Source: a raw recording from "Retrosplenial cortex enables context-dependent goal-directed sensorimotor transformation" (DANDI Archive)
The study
Thirsty head-fixed mice learn to lick for water within 1 s of a 3 ms deflection of one whisker, but only while one of two background noises plays; licking after a tone is always rewarded. The authors ask how context changes cortical activity from sensation to movement.

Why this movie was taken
It is one of many task recordings, not chosen for what it shows. Widefield fluorescence of the left dorsal cortex through the skull, awake male; GCaMP6f in layer 2/3 excitatory neurons (line inferred), brighter meaning more population calcium. Single cells are not resolved; blood volume and movement also alter brightness. One dF/F panel, each pixel's 25th percentile subtracted, -1.5% (black) to +4.8% (white), no haemodynamic or motion correction. 200 frames, 0.15 s each (15 raw frames averaged), 0-29.85 s. Anterior right, lateral up, midline at bottom; top right corner outside the brain. Approximate atlas positions (x from left, y from top, %): whisker S1 (36,42), whisker S2 (34,26), tongue/jaw S1 (61,41), tongue/jaw M1 (74,52), anterolateral motor (80,66), whisker M1/M2 (70,81), retrosplenial (43,90). Pink noise, whisker rewarded. Events: whisker 2.9 s, lick ~3.2 s, water; no-stimulus trial 13.7 s, no lick response; whisker 27.7 s, lick ~28.0 s, water. Other movements are not listed.

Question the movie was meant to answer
Does cortical fluorescence change around whisker deflections, licking and the no-stimulus trial, and if so where and when?

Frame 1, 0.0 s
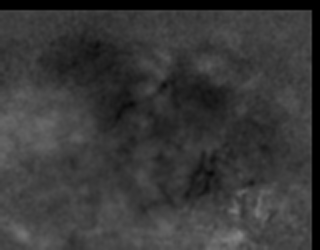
The left dorsal cortex of this thirsty mouse is in a quiet, patchy state before the first whisker deflection, with no area strongly active. Layer 2/3 excitatory neurons here probably carry GCaMP6f, which brightens when spiking lets calcium in, so each patch pools many cells and their processes.

From other work, a whisker deflection reaches whisker S1 through brainstem and thalamus, and S1 excites S2 and whisker motor cortex within tens of milliseconds. Licking engages tongue/jaw motor and anterolateral motor cortex, and the moving tongue and jaw send signals back to sensory cortex. Each frame averages 0.15 s, so the first steps of that relay will merge. The task asks whether a 3 ms deflection becomes a lick when the background noise says it pays; here pink noise marks it as rewarded.

For now, the lateral cortex around whisker S2 and the region near tongue/jaw S1 sit close to their low baseline, while posterior cortex, probably visual, and a medial frontal strip near whisker M1/M2 are modestly brighter. This unevenness probably reflects spontaneous activity or arousal. The thin branching dark and bright lines follow vessels, so blood volume or slight brain movement contributes there.

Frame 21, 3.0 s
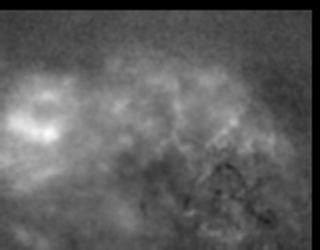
Much of the lateral sensory cortex shifted into a more active state before the whisker moved, so only part of this frame's brightness can belong to the deflection at 2.9 s. The GCaMP6f signal around tongue/jaw S1 and lateral to it had risen by 1.5 s and stayed raised, while posterior hotspots appeared, moved and faded, as spontaneous activity does. The brightest, an arc of probably visual cortex, had been building since about 2.4 s and gains only about 0.3% here, so it is ongoing activity rather than a touch response. Whisking, body movement or arousal could drive this background.

About 0.1 s after the deflection and before the lick, whisker S1 gains about 1% within one frame and becomes a local focus, S2 gains about 0.6%, and frontal cortex around whisker M1/M2 and anterolateral motor cortex gains about as much. This fits a whisker response: in other trained mice, a deflection excites whisker S1 and S2 and then whisker motor cortex [PMC8285666]. One trial over a rising background cannot prove it, and the frontal part may already include preparation to lick. The altered vessel pattern in frontal cortex suggests blood-volume change or brain motion there.

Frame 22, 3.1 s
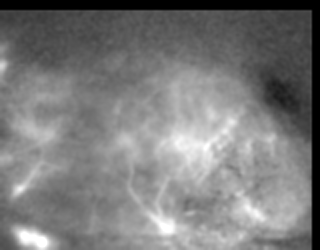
As the mouse turns from sensation to licking, activity rises across sensorimotor and frontal cortex, probably reflecting the motor command plus movement of the tongue, jaw and body. The lick falls at about 3.2 s, within or beside this 0.15 s average, so preparation and feedback cannot be separated. GCaMP6f signal increases broadly around tongue/jaw M1 and anterolateral motor cortex, but most strongly just medial to tongue/jaw S1, probably in limb sensorimotor cortex, suggesting that the whole body joins in. Frontal cortex near whisker M1/M2 also brightens.

Whisker S1 and S2 do not build further, so the rise that followed the deflection has already levelled off. The posterior arc has lost about a third of its signal, which fits a passing event.

The brightest spots do not read as neural hotspots: sharp branches converge on one near the midline, as veins do. Their appearance within one frame points to brain movement, perhaps with a blood-volume change, which may inflate the frontal rise too.

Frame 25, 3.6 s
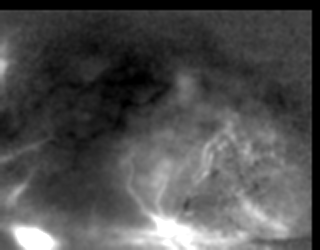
The first lick gives way to a split cortical state: activity gathers in orofacial and frontal areas, then wanes, while whisker cortex falls quiet. By 3.3 s, the GCaMP6f signal peaks in a compact focus between tongue/jaw S1 and M1, within a brighter frontal field including anterolateral motor cortex. This place and timing fit tongue and jaw commands plus returning touch, though a nearby vessel prevents certainty.

The focus dims and spreads by 3.5 s, and the frontal field fades by 3.6 s. A small patch lateral to tongue/jaw S1 and a medial one, probably in limb cortex, outlast it, perhaps as licking or posture continues.

Whisker S1 and S2 darken progressively below their low baseline. Falling activity, perhaps through inhibition, may contribute, but the dark branching lines suggest growing blood volume also absorbs light. The midline vessel signal grows and persists, so a brief jolt alone cannot explain it; sustained brain displacement could.

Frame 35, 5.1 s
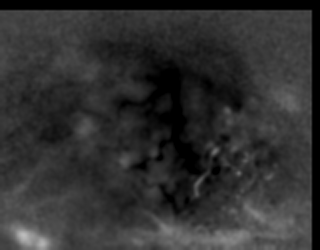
The cortex passes from the orofacial burst into a brief limb-area event, then a vascular aftermath. As the frontal field fades by 3.9 s, the GCaMP6f signal gathers posterior and medial to tongue/jaw S1, probably in limb cortex, and peaks near 4.3 s as a compact patch that wanes by 4.8 s. A posture or paw movement during drinking could drive it, though no movement record confirms this. Whisker S1 and S2 are darkest at 3.8-3.9 s and recover by 4.5 s. Smaller patches near and behind whisker S2, then at the far lateral frontal edge, come and go too late to be the direct whisker response.

Meanwhile a dark tree of vessels sharpens, then by 5.1 s widens and deepens through tongue/jaw S1 into the spent limb area. Arterioles elsewhere dilate about one to two seconds after local activity, so more haemoglobin probably absorbs the light here; the darkness need not mean silent neurons. The midline vessel glare weakens at 3.9 s, strengthens again with the limb event near 4.2 s and fades by about 5 s. That pairing supports renewed body movement, and means brain displacement may inflate the limb peak.

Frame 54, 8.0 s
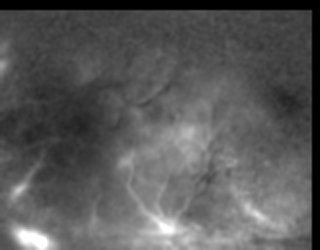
The cortex clears the vascular aftermath of the lick, then enters a new active state with no listed task event. By 6.0 s the dark tree has given way to a diffuse dark patch over limb cortex, about 1.7 s after that area's activity peaked. This fits a blood-volume increase spreading from larger vessels into the capillary bed, though reduced firing could add to it. Most of the darkness lifts by 6.6 s.

The GCaMP6f signal then rises in patches across lateral cortex and, by 7.5 s, gathers lateral and posterior to tongue/jaw S1, probably in orofacial sensory cortex. By 8.0 s that patch has faded and limb and frontal cortex brighten, while cortex behind whisker S1 stays low. An unlisted posture or paw movement could drive this sequence.

The veins converging near the midline light up again, with another vessel behind whisker S1. Their return without a deflection ties them to movement or venous blood changes rather than to touch, and makes the size of the limb rise uncertain.

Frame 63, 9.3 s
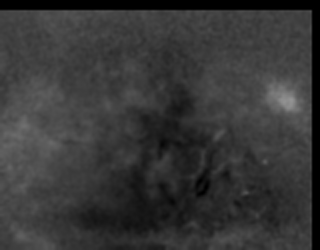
The cortex runs a second limb-area event, with no listed deflection or lick to trigger it. The GCaMP6f signal first spans limb and frontal cortex at 8.1 s, then by 8.4 s condenses into a broad patch posterior and medial to tongue/jaw S1, which shrinks by 8.7 s and is nearly gone by 9.0 s. The midline vein glare collapses by 8.4 s while the patch stays strong, so my earlier doubt about the limb rise eases: local neurons probably produce much of it. A paw or posture movement is a likely cause, and this suggests that the similar patch after the first lick also reflected body movement rather than touch of the whisker.

By 9.3 s the limb area has turned dark, with dark vessel edges, and the darkness extends toward retrosplenial cortex. Blood volume rising about a second after activity probably contributes, as before. Posterior cortex meanwhile recovers modestly. A spot at the far lateral frontal edge flips from dark to bright, perhaps through tissue displacement or vessel changes.

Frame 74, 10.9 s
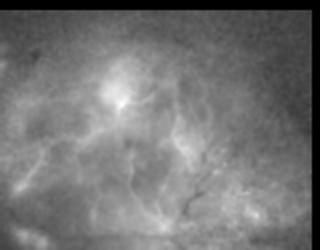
The cortex passes from a limb-area trough into widespread activation, again without a listed task event. A posterior patch, probably visual cortex, strengthens by 9.6 s, narrows, then expands toward whisker S1 by 10.7 s, while patches near tongue/jaw S1 and then between whisker S1 and S2 brighten. By 10.9 s the posterior patch has dispersed and GCaMP6f signal is concentrated at the S1-S2 border, with a broad rise through limb and medial frontal cortex. Spontaneous whisking or an arousal change could recruit these areas; a whisker-area hotspot is therefore not proof of a deflection.

Limb cortex stays dark until about 10.7 s, more than two seconds after its 8.4 s peak, consistent with slowly clearing blood volume, though low firing may contribute. Its brightening within the next 0.3 s is too abrupt for clearance alone. Many branching vessels brighten at the same moment, so brain movement or reduced blood absorption probably inflates the rise, including the hotspot's sharp medial tip.

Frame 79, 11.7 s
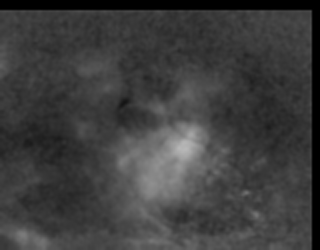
The cortex hands activity from the whisker S1-S2 border to limb cortex in its strongest burst so far, again without a listed task event. Within one frame the S1-S2 hotspot fades and GCaMP6f signal posterior and medial to tongue/jaw S1 exceeds the display range at 11.1 s; by 11.3 s it shrinks to a narrow focus, while a patch lateral to tongue/jaw S1 and medial frontal cortex brighten briefly. A whisking bout that grows into a paw or body movement could produce this order.

The vein glare near the midline and behind whisker S1 rises with the burst, as a dark spot opens at the anterolateral edge. Opposite changes at separate edges favour brain displacement, so the peak is probably inflated. By 11.7 s these signs have largely cleared, yet limb cortex stays raised and brightens again anteriorly, so its neurons probably remain active. Whisker S1 darkens around a sharp vessel-like streak, where blood absorption probably adds to reduced firing.

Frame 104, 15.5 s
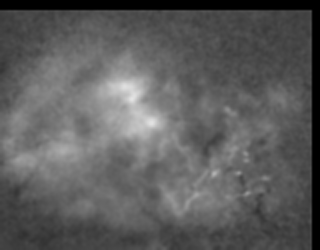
The cortex repeats its limb-burst aftermath, then redistributes its activity during the no-stimulus trial. The limb-area GCaMP6f signal collapses by 12.3 s as a dark vessel tree sharpens. By 12.9 s the darkness becomes a compact patch over limb cortex, which shrinks by 14.3 s and is largely gone by 15.5 s. This third burst-then-dark sequence strengthens the case for blood volume following local activity, though reduced firing could deepen it.

Surrounding cortex is already rising before the trial at 13.7 s. From 13.8 s a band lateral to tongue/jaw S1 strengthens, reaching tongue/jaw M1 by 14.4 s and holding near 2%, while whisker S1 and retrosplenial cortex decline. Nothing was delivered to evoke this, so a facial movement without a lick response could explain it, or chance; bright vessels suggest brain movement or blood changes contribute. By 14.8 s activity is scattered, including near retrosplenial cortex.

By 15.5 s two foci stand out, one near the whisker S1-S2 border and one anteromedial to it, without a deflection. Spontaneous whisking or arousal could drive them, and their peak exceeds the level whisker S1 reached after the first deflection.

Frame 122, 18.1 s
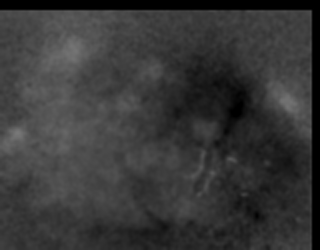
The cortex lets its whisker-area activity fade, then fires a fourth limb-area burst, again without a listed task event. The focus near the S1-S2 border is nearly gone by 15.9 s, its anteromedial partner follows, and posterior cortex dims by 16.4 s. At 16.8 s GCaMP6f signal surges posterior and medial to tongue/jaw S1, probably in limb cortex, with a smaller patch behind it. A body movement following a bout of whisking could produce this order. Vein glare and a dark anterolateral edge return, so brain displacement probably inflates the peak.

By 17.2 s the burst broadens and dims, with that glare largely receding, and by 17.7 s it is mostly spent. The darkness that follows is deepest between tongue/jaw S1 and M1 at 18.1 s, around a vessel-like streak that was already darkening before the burst, while a small limb patch stays brighter. This weakens my earlier picture of darkness simply tracking the most active tissue: blood entering shared supply vessels, falling orofacial activity or tissue shift could each contribute.

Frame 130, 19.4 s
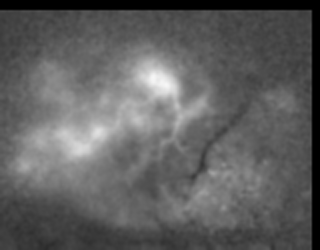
The cortex moves from the aftermath of the limb burst into widespread sensory activation, again without a listed task event. The dark patch over limb cortex at 18.3–18.6 s, under two seconds after that burst, lifts by 19.2 s. The orofacial darkness clears too, leaving one sharp dark vessel, which supports blood absorption there, though tissue shift could also sharpen it.

As blood signals clear, GCaMP6f signal rises first far posterolaterally, perhaps in auditory or temporal cortex, then near retrosplenial cortex until 18.8 s. It gathers by 19.2 s in a broad posterior field, probably visual cortex reaching the edge of whisker S1. By 19.4 s the strongest activity lies lateral and posterior to tongue/jaw S1, probably in orofacial sensory cortex, while retrosplenial cortex has dimmed.

This posterior-to-lateral order recalls the build-up near 10 s, so spontaneous whisking, facial movement or arousal may recruit a recurring network. Bright vessels joining the lateral focus suggest movement or blood changes inflate it.

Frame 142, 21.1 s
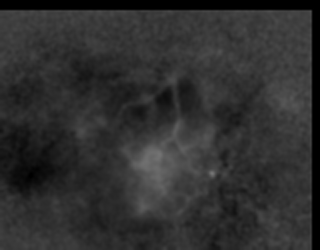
The cortex hands activity from whisker and posterior areas to orofacial cortex and then limb cortex, again with no listed task event. As the lateral focus fades, a moderate rise settles over whisker S1 at 20.0 s, and by 20.3 s retrosplenial cortex and tongue/jaw S1 brighten. At 20.4 s the GCaMP6f signal surges in two orofacial foci on either side of tongue/jaw S1. Frontal and limb cortex join at 20.6 s, limb cortex peaks at 20.7 s, and by 20.9 s the activity gathers just medial to tongue/jaw S1; by 21.1 s only a dim posterior limb patch remains. Jaw movement or spontaneous licking growing into body movement could produce this order. Vein glare returns with the limb peak and makes its size uncertain, but it is absent at 20.4 s, so it does not explain the orofacial foci.

The posterior field darkens about a second after its own activity, then the darkness spreads, which fits blood volume rising there too. The dark pockets lateral to tongue/jaw S1 appear by 21.1 s, about 0.7 s after the surge began, early for its blood response; reduced firing, tissue shift or delayed blood from the 19.4 s focus could contribute.

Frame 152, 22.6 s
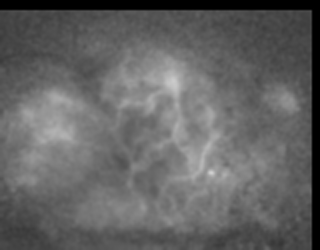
The cortex clears the dark aftermath of the orofacial surge, then rebuilds activity from posterior to lateral areas, again without a listed task event. The dark pockets around tongue/jaw S1 merge and deepen by 21.5 s, about a second after the surge began, then extend over tongue/jaw M1 as the limb patch fades. This later peak fits rising blood volume better than the pockets' early onset did, though reduced firing could contribute.

GCaMP6f signal rises in posterior, probably visual, cortex by 21.6 s while orofacial cortex is still dark, reaches about 2% by 21.9 s and stays there through 22.6 s. Orofacial sensory cortex joins by 22.2 s, and a medial band near retrosplenial cortex peaks at 22.4 s, so posterior activity continues as the others are recruited rather than being handed on. A third run in which posterior cortex leads, after those near 10 and 19 s, favours a recurring network linked to arousal or facial movement.

The vessel tree brightens gradually through 22.6 s, so vessels constricting back and absorbing less light probably inflate the orofacial rise; a brief jolt fits less well. Limb cortex stays comparatively dim.

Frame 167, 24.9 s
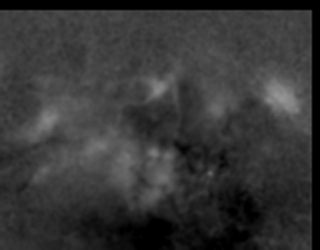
The cortex passes activity from posterior to orofacial areas, then into a broad sensorimotor burst that outlasts itself in limb cortex, again with no listed task event. Posterior cortex goes quiet by 23.1 s. The GCaMP6f signal peaks near tongue/jaw S1 at 23.4 s and just lateral and posterior to it at 23.7 s. At 23.9 s limb cortex jumps within one frame to the top of the display range while orofacial and frontal cortex rise with it; by 24.3 s the frontal part has faded, and limb cortex stays near or above 3% to 24.6 s. Facial movement or spontaneous licking growing into a body movement could produce this order; whisker S1 never becomes a focus.

One vessel medial to tongue/jaw S1 turns from bright to dark by 23.4 s, before the limb burst, while its neighbours stay bright. That selectivity suggests an arteriole dilating after the orofacial activity rather than whole-brain movement.

Vein glare and a darkened anterolateral edge accompany the 23.9 s peak, so brain displacement probably inflates it. By 24.3 s the midline is dark, and by 24.6 s the anterolateral edge is bright, yet limb cortex remains strong, so local neurons probably sustain it. The patch breaks up by 24.9 s as darkness spreads through medial and frontal cortex; falling activity, blood volume and the brain shifting back probably combine.

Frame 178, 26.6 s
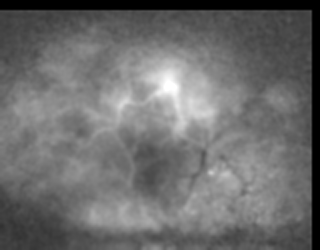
The cortex clears the dark aftermath of the limb burst, then enters widespread activation about a second before the next whisker deflection, with no listed task event. By 25.2 s dark vessels replace the limb activity, and by 25.5 s they merge into a patch beside tongue/jaw S1, while a dark arc spreads from posterior cortex to the edge of whisker S1. Blood volume probably contributes to both, alongside reduced firing.

At 25.9 s the GCaMP6f signal rises first in an arc from lateral to tongue/jaw S1 to a focus near anterolateral motor cortex, while posterior cortex is still dark. This weakens my posterior-to-lateral sequence as a fixed rule, although blood absorption could hide a posterior rise.

By 26.6 s activity is strongest lateral and posterior to tongue/jaw S1, and retrosplenial cortex joins. Facial movement or arousal could drive this. Progressively brightening vessels suggest less blood absorption inflates it, yet one vessel medial to tongue/jaw S1 stays dark and limb cortex lags. The coming deflection will meet an already active cortex.

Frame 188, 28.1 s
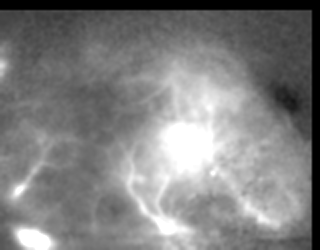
The cortex goes from a fading spontaneous state to its most intense burst so far, which begins around the second lick rather than clearly at the deflection. GCaMP6f signal shifts to whisker S1, peaking at 26.7 s before any deflection, spreads posteriorly by 27.0 s, then fades by 27.3 s as limb cortex recovers from its dark phase. By 27.6 s patches form lateral to tongue/jaw S1 and near it. The deflection therefore meets a partly quieted cortex, less active than it was a second earlier.

About 0.1 s after it, whisker S1 shows no rise and S2 at most a slight one. In the next frame both gain about 0.5%, but the whole cortex gains more, so any response is small, brief or hidden. That same frame, starting at 27.9 s and including the lick at about 28.0 s, already carries the burst: signal just medial to tongue/jaw S1, probably in limb cortex, exceeds the display range and spreads further by 28.1 s, with orofacial and frontal cortex raised. This repeats the first lick's pattern and fits licking plus body movement, with command and feedback merged. Vein glare and a dark anterolateral spot suggest brain displacement inflates the peak.

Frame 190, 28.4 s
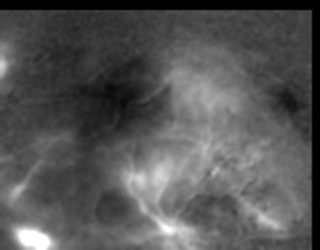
The second lick's burst collapses within one frame, leaving a weaker orofacial response and a small medial remnant while whisker cortex turns dark. The GCaMP6f signal just medial to tongue/jaw S1 was beyond the display range for only two frames, about 0.3 s, and by 28.2 s has dropped to a moderate level. Its neurons were therefore probably driven briefly, though a population signal averaged over 0.15 s cannot show whether they fired together. The midline vein glare and dark anterolateral spot outlast that collapse, so displacement alone probably did not make the peak, though it may have added to it.

The field lateral to tongue/jaw S1 fades more slowly, as continued licking or returning touch could cause. By 28.4 s two patches stand out farther posterior and medial, probably in limb or trunk cortex, much like the medial patch that outlasted the first lick.

Whisker S1 and S2 darken progressively, as they did after the first lick. Reduced firing could contribute, but blood volume following the spontaneous whisker S1 activity at 26.7 s also fits the delay, so this is not clear evidence of inhibition.

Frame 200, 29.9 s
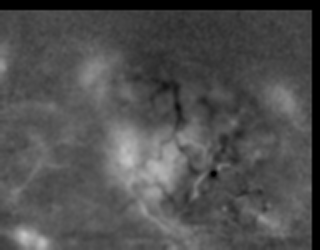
The cortex moves from the lick burst into a delayed limb-area event, while whisker cortex sinks and then recovers. The orofacial field fades by 28.8 s. The GCaMP6f signal then rebuilds posterior and medial to tongue/jaw S1, probably in limb cortex, and stays strong from 29.1 to 29.7 s. As after the first lick, this comes a second or more later and fits paw or posture movement during drinking. The vein glare dips by 28.8 s, brightens again alongside this event to 29.4 s and then fades, so movement probably accompanies it and may inflate it. Limb cortex keeps most of its signal at 29.7 s as the glare falls by half, which suggests that local neurons contribute.

Darkness over whisker S1 and S2 is deepest near 28.5-28.8 s as a diffuse patch, then leaves a sharp vessel by 29.1 s. Blood volume probably contributes, but the diffuse phase and rapid lifting by 29.4 s leave room for reduced firing or tissue shift.

By 29.9 s foci persist medial to whisker S1 and near S2, too late for the direct whisker response. Across both rewarded trials the lick-related burst is clear; a whisker response is plausible after the first deflection and not distinct after the second.

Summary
Layer 2/3 excitatory neurons, probably labelled with GCaMP6f, brighten as their populations fire, while blood volume and brain movement reshape the signal. The cortex began quiet and patchy (0.0 s), and lateral sensory areas were already active before the first deflection. Just after it, whisker S1, S2 and frontal cortex rose modestly (3.0 s). Around the first lick, activity rose in frontal cortex and just medial to tongue/jaw S1, then focused between tongue/jaw S1 and M1 (3.1-3.3 s). A probable limb-area event followed near 4.3 s. Limb bursts then recurred without listed events, near 8.4, 11.1, 16.8, 20.7 and 23.9-24.6 s, often after orofacial or whisker-area activity. Unlisted body movements could drive them. Dark vessels and then diffuse darkness often followed, deepest about one to two seconds later, as dilating vessels would produce, though reduced firing may add. The second lick brought a brief, intense burst (27.9-28.1 s) and another limb event (29.1-29.7 s), still visible at 29.9 s. Between bursts, whisker, posterior and orofacial cortex took turns or were active together.

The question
Partly. Fluorescence clearly rises around both licks, just medial to tongue/jaw S1 and in orofacial and frontal cortex (3.1-3.3 and 27.9-28.1 s). Later limb-area events follow (about 4.3 and 29.1-29.7 s). Frames 0.15 s long cannot separate motor command from sensory feedback, and brain displacement probably inflates the peaks. About 0.1 s after the first deflection, whisker S1 gained about 1%, S2 and whisker M1/M2 about 0.6% (3.0 s). This fits a whisker response, but whisker S1 also jumped as much or more without any deflection. The second deflection gave no distinct rise. Around the no-stimulus trial, activity was already rising before 13.7 s; a band lateral to tongue/jaw S1 strengthened from 13.8 s while whisker S1 declined, with nothing delivered to cause it, so one such coincidence is not a trial response. Two deflections in one context cannot show what context changes.

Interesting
1. Whisker cortex was more active spontaneously (local peaks of about 4-5% at 10.9, 15.5 and 26.7 s) than after either deflection (about 2.5-3%). Self-generated whisking or arousal may dominate this signal. I am confident of the activity, unsure of its cause. Whisker and pupil video, with many aligned trials, would test it.

2. Limb-area bursts recurred every few seconds, with or without a listed lick. In another recording of this mouse, the same area peaked around rewarded licks after both a whisker deflection and tones, so the focus goes with licking or its movements rather than with whisker touch. A GFP control mouse showed vessel and midline glare around a lick but no such compact focus, which favours neurons as its source, though one different mouse is weak evidence. Recurrence is clear; limb identity and cause are moderately uncertain. Limb mapping and paw tracking would help.

3. Darkness usually followed activity within about two seconds, sharpening along vessels before spreading. In the GFP control, a dark vessel tree merging into a dark patch also followed a lick, so blood can make this pattern without any calcium change; apparent GFP signals of similar size occur in other work [PMC12119086]. Here whisker cortex darkened within about half a second of both licks, sooner than in that control, so suppression remains possible there. Haemoglobin-sensitive reflectance imaging would measure blood volume, and electrical recordings would show whether firing falls.

